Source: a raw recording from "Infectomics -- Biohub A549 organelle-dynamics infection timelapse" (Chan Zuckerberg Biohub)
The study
The archive films live A549 human lung adenocarcinoma cells carrying fluorescent reporters, in 3D over time on Mantis, a combined label-free and light-sheet microscope, with or without virus. With this marker there are 45 dengue fields (five wells) and 9 uninfected control fields (one well).

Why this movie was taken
It is one field of that collection, not chosen for what it shows; it may be uneventful. Dengue virus was given at MOI 5. Left: light-sheet fluorescence, green = TOMM20 (mitochondria), magenta = pAL40 (viral infection reporter). The record does not describe pAL40's design; from general knowledge, flavivirus sensors of this kind are anchored in the endoplasmic reticulum and move into the nucleus once cut by the viral protease. Right: label-free phase of the same field, one plane. 67 frames, 30 min apart, 4 to 37 h after infection (taking the archive's time as that of the first frame); 0.227 µm per pixel. Frames 44, 46, 55, 59, 62 and 64 are empty and black. The fluorescence is a projection that may miss part of the cells' depth; gamma 0.7, fixed contrast, bright parts can saturate. Bleaching, drift and focus are uncorrected. Fields of one well can overlap.

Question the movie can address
Do reporter location, mitochondria and cell appearance change over time after dengue virus is added, and in which cells?

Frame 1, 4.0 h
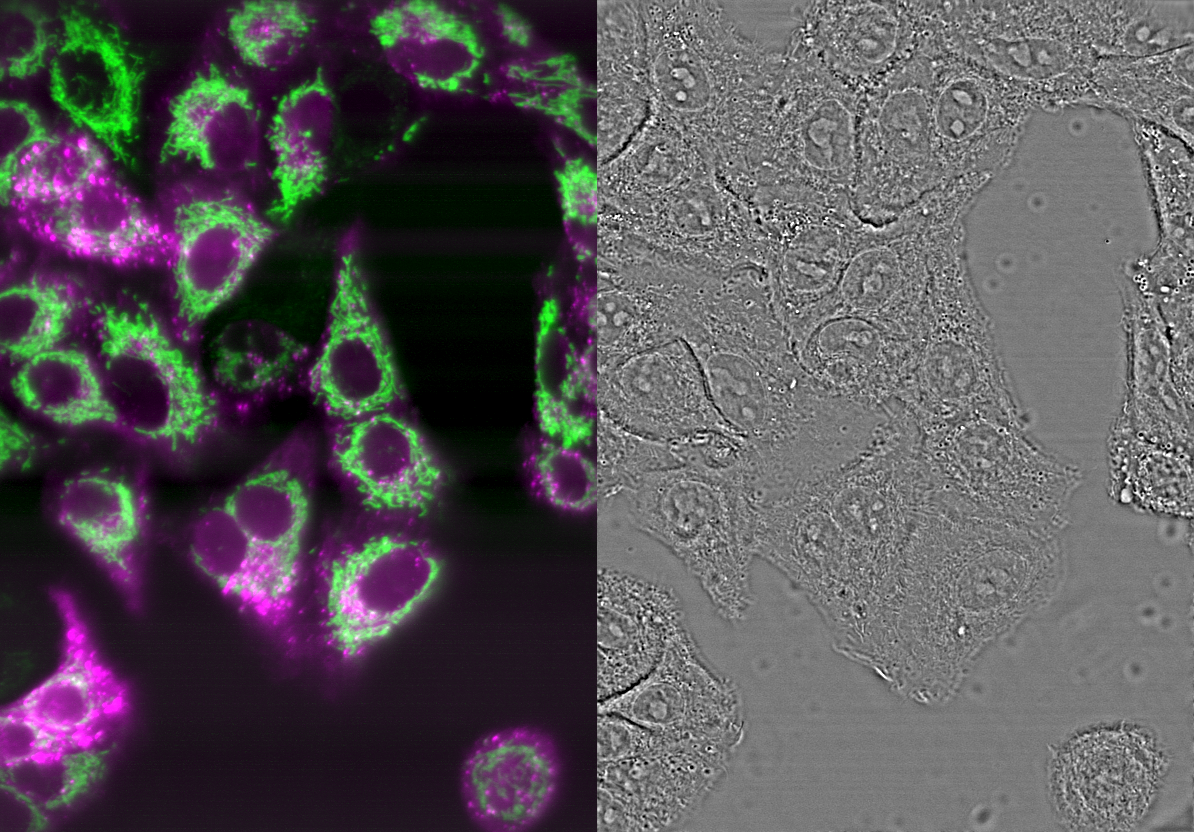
These A549 lung epithelial cells grow as a spread, patchy sheet with open substrate between the islands, and most look healthy. Their TOMM20-marked outer mitochondrial membranes form tubular networks wrapped around the nucleus, and phase shows flat cells with intact nuclei and clear nucleoli. One isolated cell is rounded, perhaps dividing or poorly attached; the frame cannot say which.

Dengue virus enters by endocytosis, and its RNA is translated and copied on endoplasmic reticulum membranes, where the viral NS2B-NS3 protease cuts the viral polyprotein. If pAL40 works like similar sensors, that protease would also free it from the ER to enter the nucleus. The experiment therefore asks which cells develop protease activity, and whether their mitochondria, which dengue is known from other work to remodel, change with it.

At 4 h, pAL40 lies mostly in cytoplasmic clumps and puncta beside the nucleus, at levels that differ greatly between neighbours; TOMM20 also varies, with one cell very dim. This probably reflects unequal reporter expression rather than infection. Many nuclei, including a touching pair that may share one cell, already carry a faint, even pAL40 haze. So early after virus addition, this is best taken as baseline, whether uncut leakage or out-of-focus light, and infection must be read as nuclear signal rising above it.

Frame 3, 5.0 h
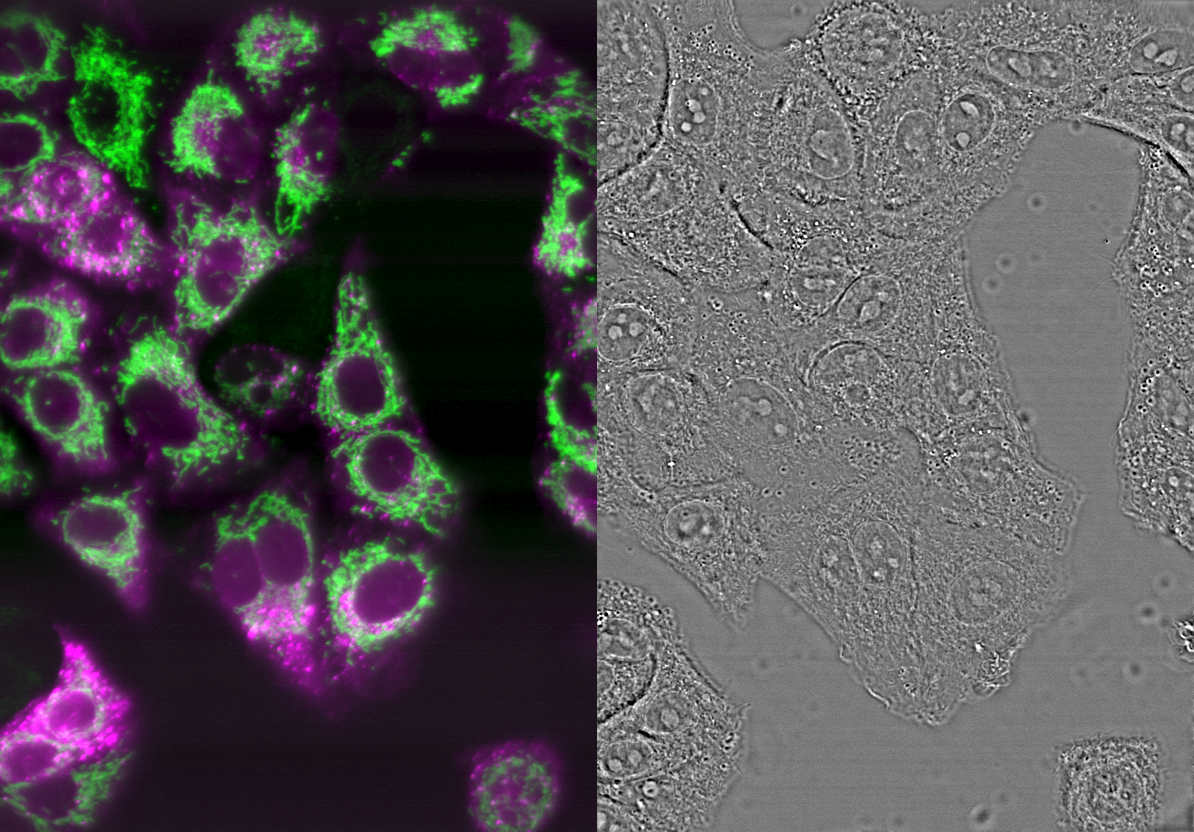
The cells are still in ordinary upkeep and movement, with no sign yet of protease activity. pAL40 stays in the same juxtanuclear clumps, and its nuclear haze does not rise clearly above the 4 h baseline in any cell. That fits an infection that has not yet made enough protease to detect, though it cannot show which cells have taken up virus.

The TOMM20 networks remain tubular but rearrange within half an hour. In one large cell left of centre, mitochondria that lined one side of the nucleus regroup into a cap above it and a looser lobe below. This is probably normal microtubule-based transport plus fission and fusion, combined with cell movement. The sheet's free edge also ruffles and shifts slightly.

The two touching nuclei stay pressed together and share one mitochondrial mass and pAL40 patch, strengthening the case for a binucleate cell. The isolated disc-shaped cell has neither divided nor spread and shows no condensed plate, so it is not yet visibly in mitosis; whether it is preparing to divide or simply attaches poorly cannot be said.

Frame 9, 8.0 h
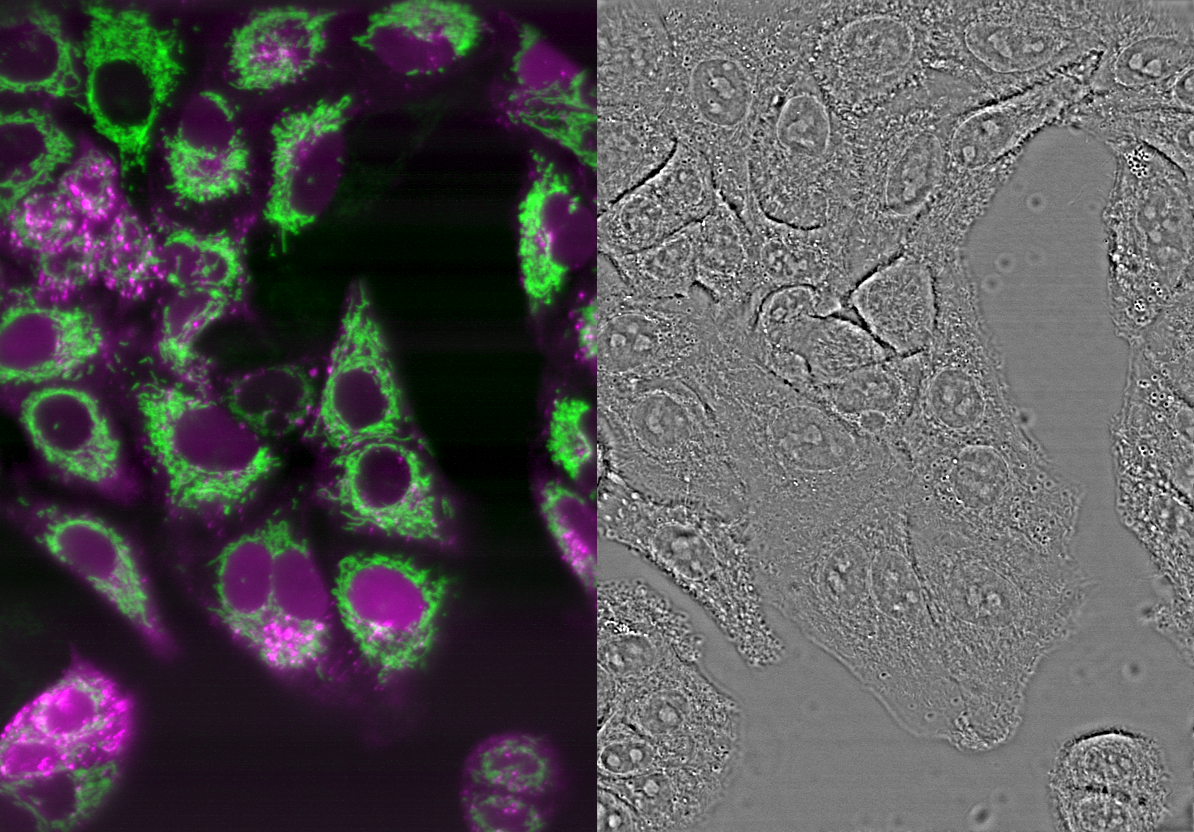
Four cells divide in this interval, so dengue exposure has not yet stopped the cell cycle here. The two pAL40-rich neighbours and the TOMM20-bright cell beside them round up and split between about 5.5 and 6.5 h, then their daughters flatten back into the sheet. The isolated round cell shows a metaphase-like plate at 7 h and two daughters by 7.5 h.

During mitosis TOMM20 networks condense into compact masses, and both daughters receive mitochondria; tubules are returning by 8 h. The daughters also inherit pAL40 clumps, which stay mostly outside their nuclei.

The cell beside the binucleate one is the first infection candidate: its nuclear pAL40 starts to climb at about 6.5 h and is nearly double its baseline by 8 h, as its juxtanuclear clumps fade, which would fit protease release. The large cell left of centre rises too, from a dimmer start, to roughly twice its earlier level by 8 h. Smaller rises in a few other nuclei could reflect focus or cell shape. The candidate's mitochondria remain tubular.

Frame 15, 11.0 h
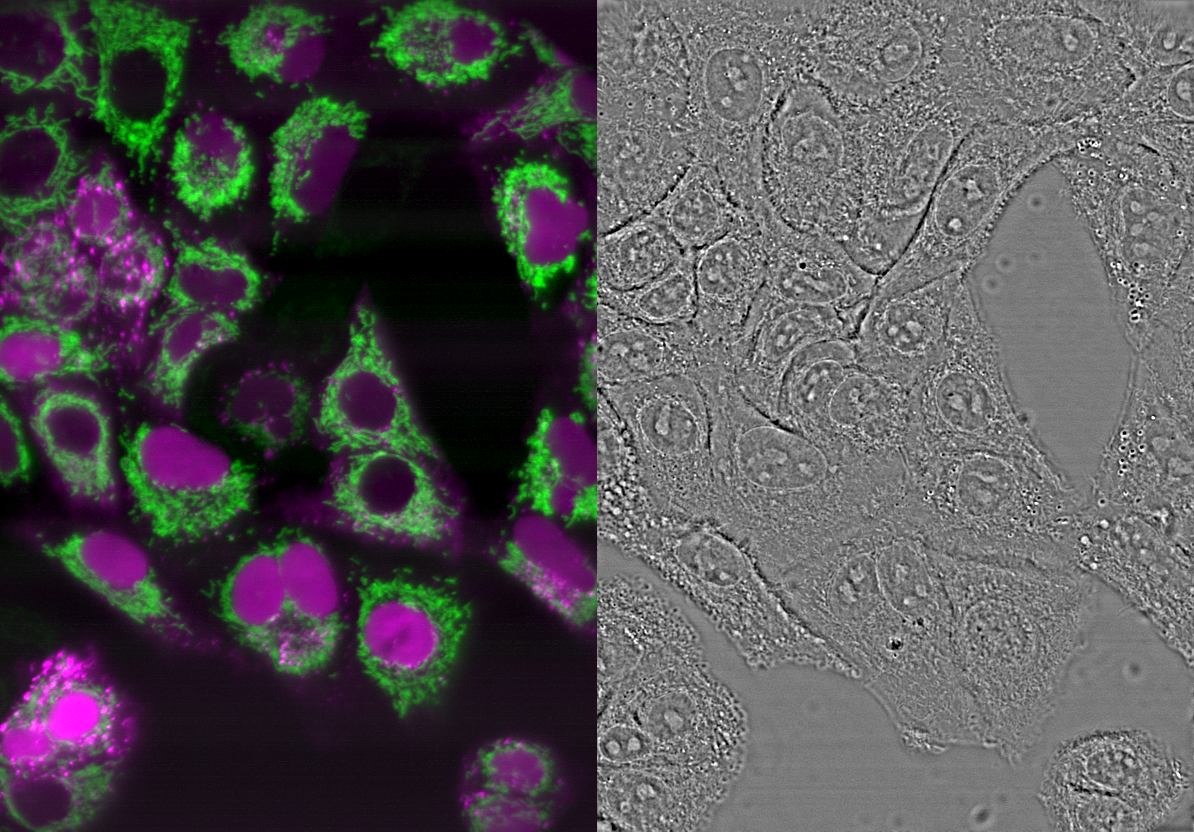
Dengue protease activity is probably now spreading through part of the sheet, one cell at a time. The earlier candidate's nucleus stays bright with pAL40. The large cell left of centre, already rising at 8 h, keeps filling, and the spindle-shaped cell, the strongly expressing cell at lower left and several cells across the gap follow between about 8.5 and 11 h. In the binucleate cell both nuclei rise while the shared juxtanuclear clumps fade, as expected if cut reporter from one cytoplasm reaches both. This redistribution is stronger evidence than brightness alone. Uninfected control fields of the same collection show no such filling over these hours, which argues against slow leakage, and a dengue sensor of this design began entering nuclei at about 8 h in other work (PMC9640912).

The response is uneven: the two stacked cells beside the gap, the TOMM20-bright cell near the top and the lower-left cell's immediate neighbour keep dark nuclei. They may be uninfected, slower or poor expressers.

Positive cells keep tubular mitochondria and intact nuclei. In the large cell the network gathers on one side of the nucleus, within the normal rearrangement seen earlier. Cells on both sides of the gap meet at its lower end, so migration continues.

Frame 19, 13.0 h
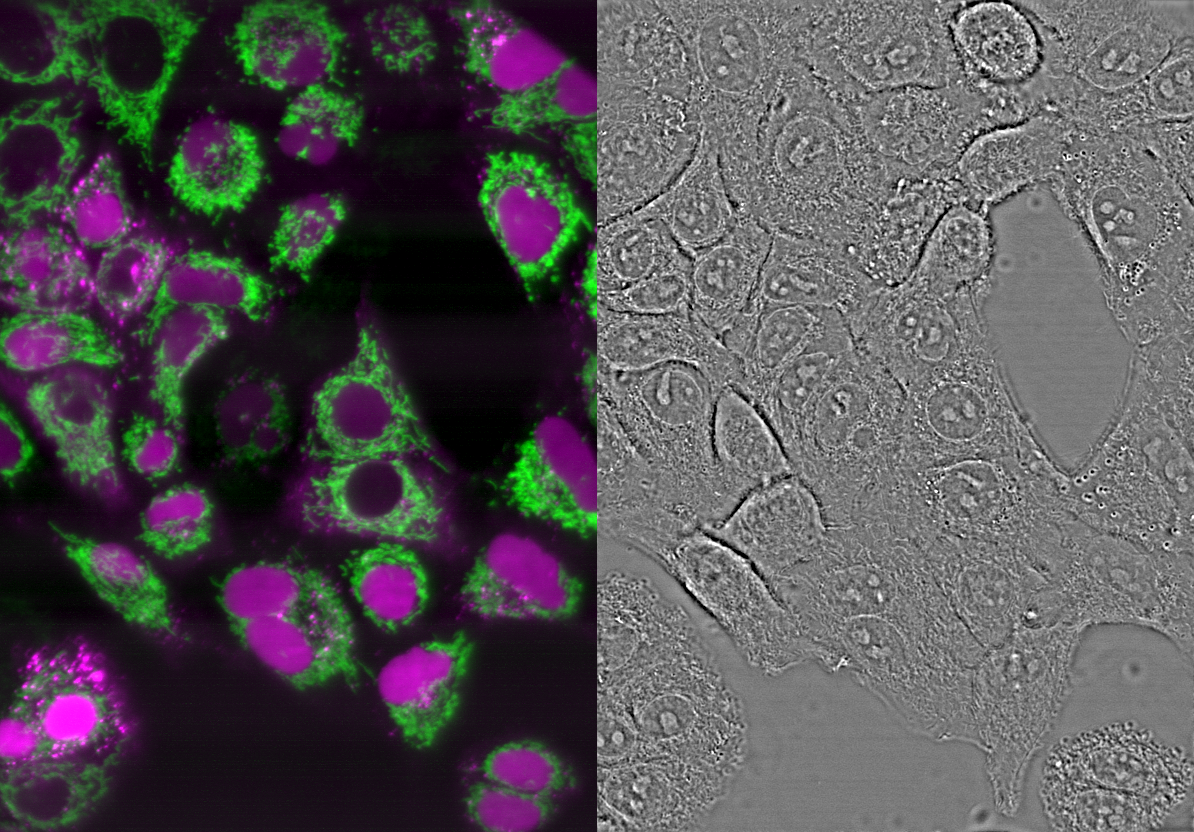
Protease activity, if that is what nuclear pAL40 reports, does not stop these cells dividing. The first candidate is in cytokinesis at 11.5 h, a cell near the top of the gap rounds at 12 h and has split by 12.5 h, and the large cell left of centre rounds at 12.5 h and is two daughters by 13 h. A nearly unlabelled cell on the gap's edge also rounds at 12.5 h and divides by 13 h, and another at the top is rounded at 13 h. One daughter from the 12 h division already has a two-lobed nucleus at 13 h.

Division also tests the reporter. Nuclear pAL40 disperses in the candidate as it divides, then refills both daughter nuclei within half an hour. A soluble, import-competent pool would do this once nuclear envelopes re-form, and daughters inherit it. Mitosis alone probably does not cause the shift, since the candidate and large cell were positive beforehand.

Mitochondria scatter as short pieces in mitosis, probably through normal mitotic fission, and regroup around daughter nuclei. The isolated pair's nuclei now brighten too. Of the stacked cells, the upper one's nucleus begins to rise, about doubling between 11 and 13 h, while the lower one stays dark.

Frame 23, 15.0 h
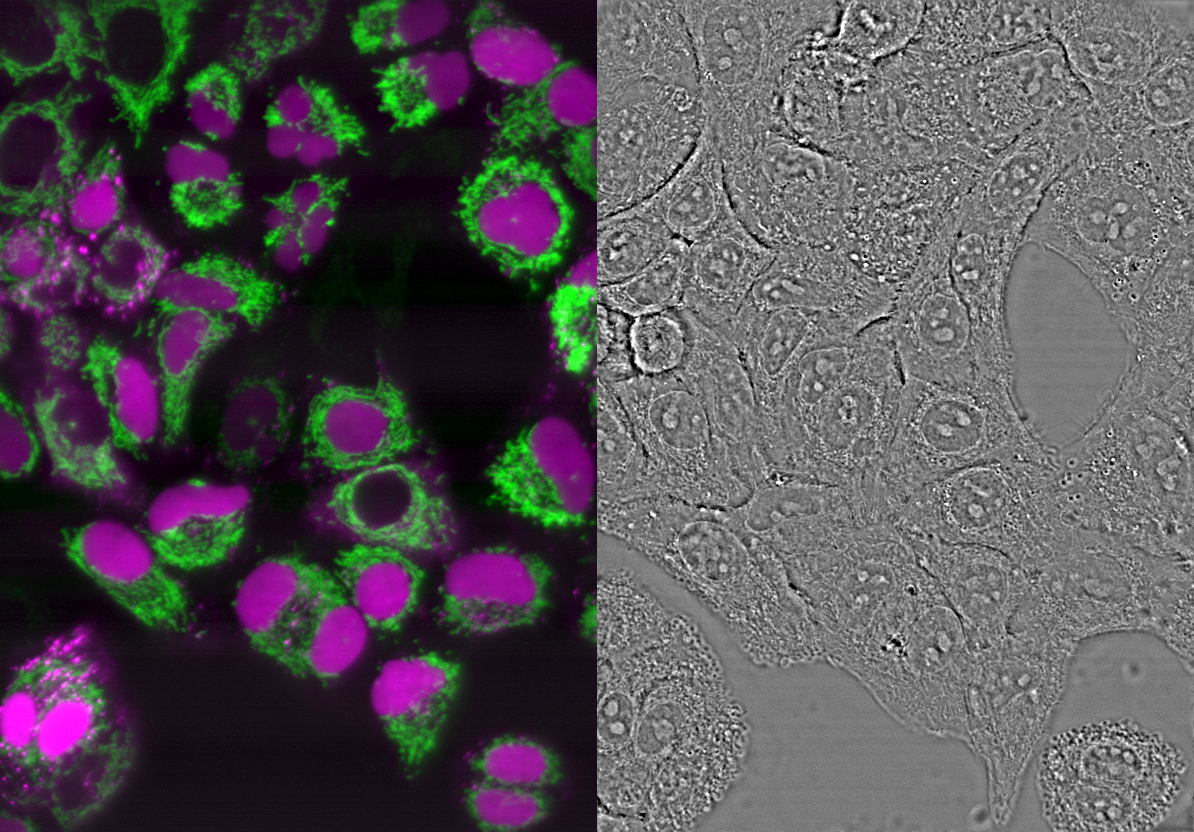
Protease activity probably continues to build in the upper of the two stacked cells beside the gap: its nucleus fills steadily with pAL40, to between three and four times its 11 h level by 15 h, without dividing. Its neighbour stays dark, so the response is still cell by cell. The upper cell's mitochondria draw in around the nucleus but remain tubular, within normal rearrangement.

Positive cells keep cycling. The top cell rounded at 13 h has split by 13.5 h. A positive cell below and to its left rounds at 14 h with pAL40 dispersed, divides by 14.5 h, and both daughter nuclei refill by 15 h. Two more cells, one at the top and one at the left, are rounded at 15 h. A dark-nucleus cell, the lower-left bright cell's neighbour, also divides at about 14-14.5 h, and its daughters' nuclei stay dark at 15 h: the first sign that mitosis by itself does not load the nucleus.

Nuclei now begin to change shape. One daughter of the large cell left of centre has a notched nucleus at 14 h, bent over its mitochondria by 15 h. The two sister cells born at 12.5 h near the top have nuclei in several lobes, one within an hour of division, so faulty division is plausible there, though infection could contribute. The binucleate cell's nuclei move apart around shared mitochondria. Cells bordering the shrinking gap carry almost no reporter, so their infection cannot be judged.

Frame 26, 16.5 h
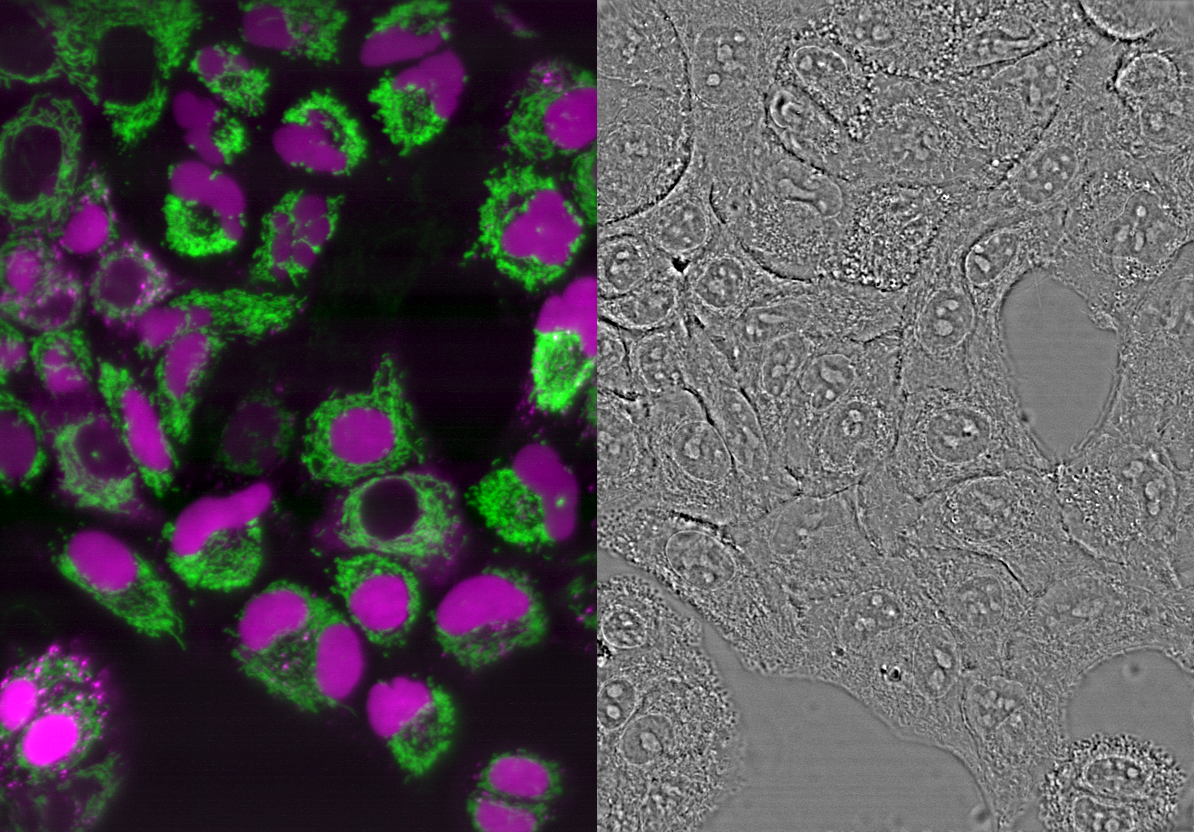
Nuclear reshaping, first seen in single cells at 14-15 h, now spreads through many pAL40-positive cells. In the large cell above the gap's right side, the nucleus goes from near-oval to notched and lobed as mitochondria press into it. The nucleus of the cell just left of the stacked pair and that of the cell below the gap bend around dense mitochondrial masses. The still-dark lower stacked cell keeps a round nucleus within a ring of fine tubules.

In Zika-infected cells viral ER factories merge into large masses beside the nucleus (PMC10754076), and dengue and Zika draw vimentin into a cage-like structure (PMC12968617). Such masses could indent the nucleus, and probably do here, though the ER is unlabelled and crowding could contribute. The two lobed sister cells near the top diverge: the upper one's lobes become a single crescent by 16.5 h, so its shape was not fixed at division, while the lower one's nucleus stays divided into lobes by strands of mitochondria.

The two rounded cells have divided by 15.5 h and their daughters' nuclei refill; a bright top-right cell rounds by 16 h, dispersing its pAL40. Cycling therefore continues.

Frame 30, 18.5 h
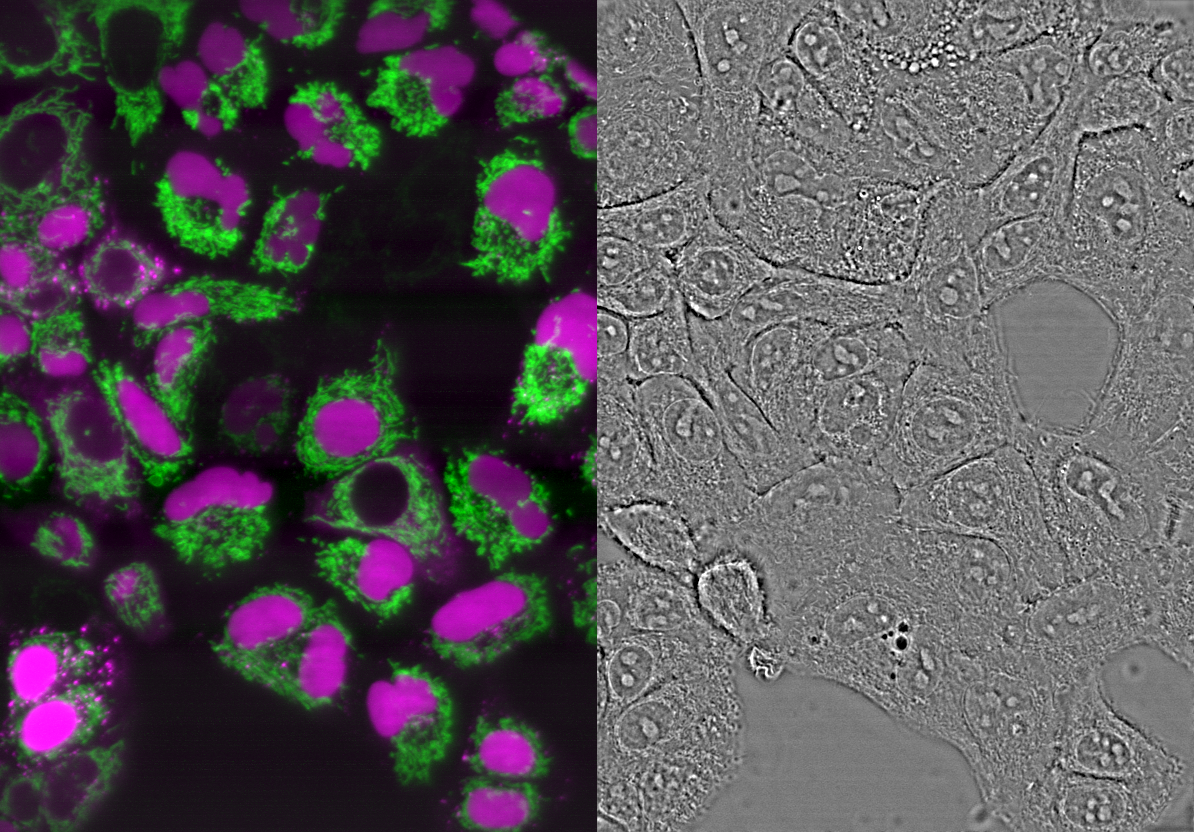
The infected-looking cells keep remodelling their nuclei, but the deformation is not a one-way collapse. Just right of the stacked pair, one pAL40-positive nucleus goes from a crescent to a large and a small lobe joined by a waist. One nucleus of the binucleate cell is notched at 18 h and smoother by 18.5 h, and the heavily lobed nucleus above it, beside the gap, becomes rounder. This suggests shifting local forces, probably from a perinuclear ER mass, cytoskeleton or crowded mitochondria, rather than nuclear breakdown. The upper stacked cell keeps a smooth nucleus despite clear pAL40, so signal and deformation are not tightly linked.

The lower stacked cell still excludes pAL40 from its nucleus while holding a faint cytoplasmic haze. It therefore expresses reporter, and probably lacks enough protease to cut it.

Division continues: the positive cell at the sheet's left edge rounds by 18 h, its pAL40 dispersing around a metaphase-like plate, and is two still-rounded daughters by 18.5 h.

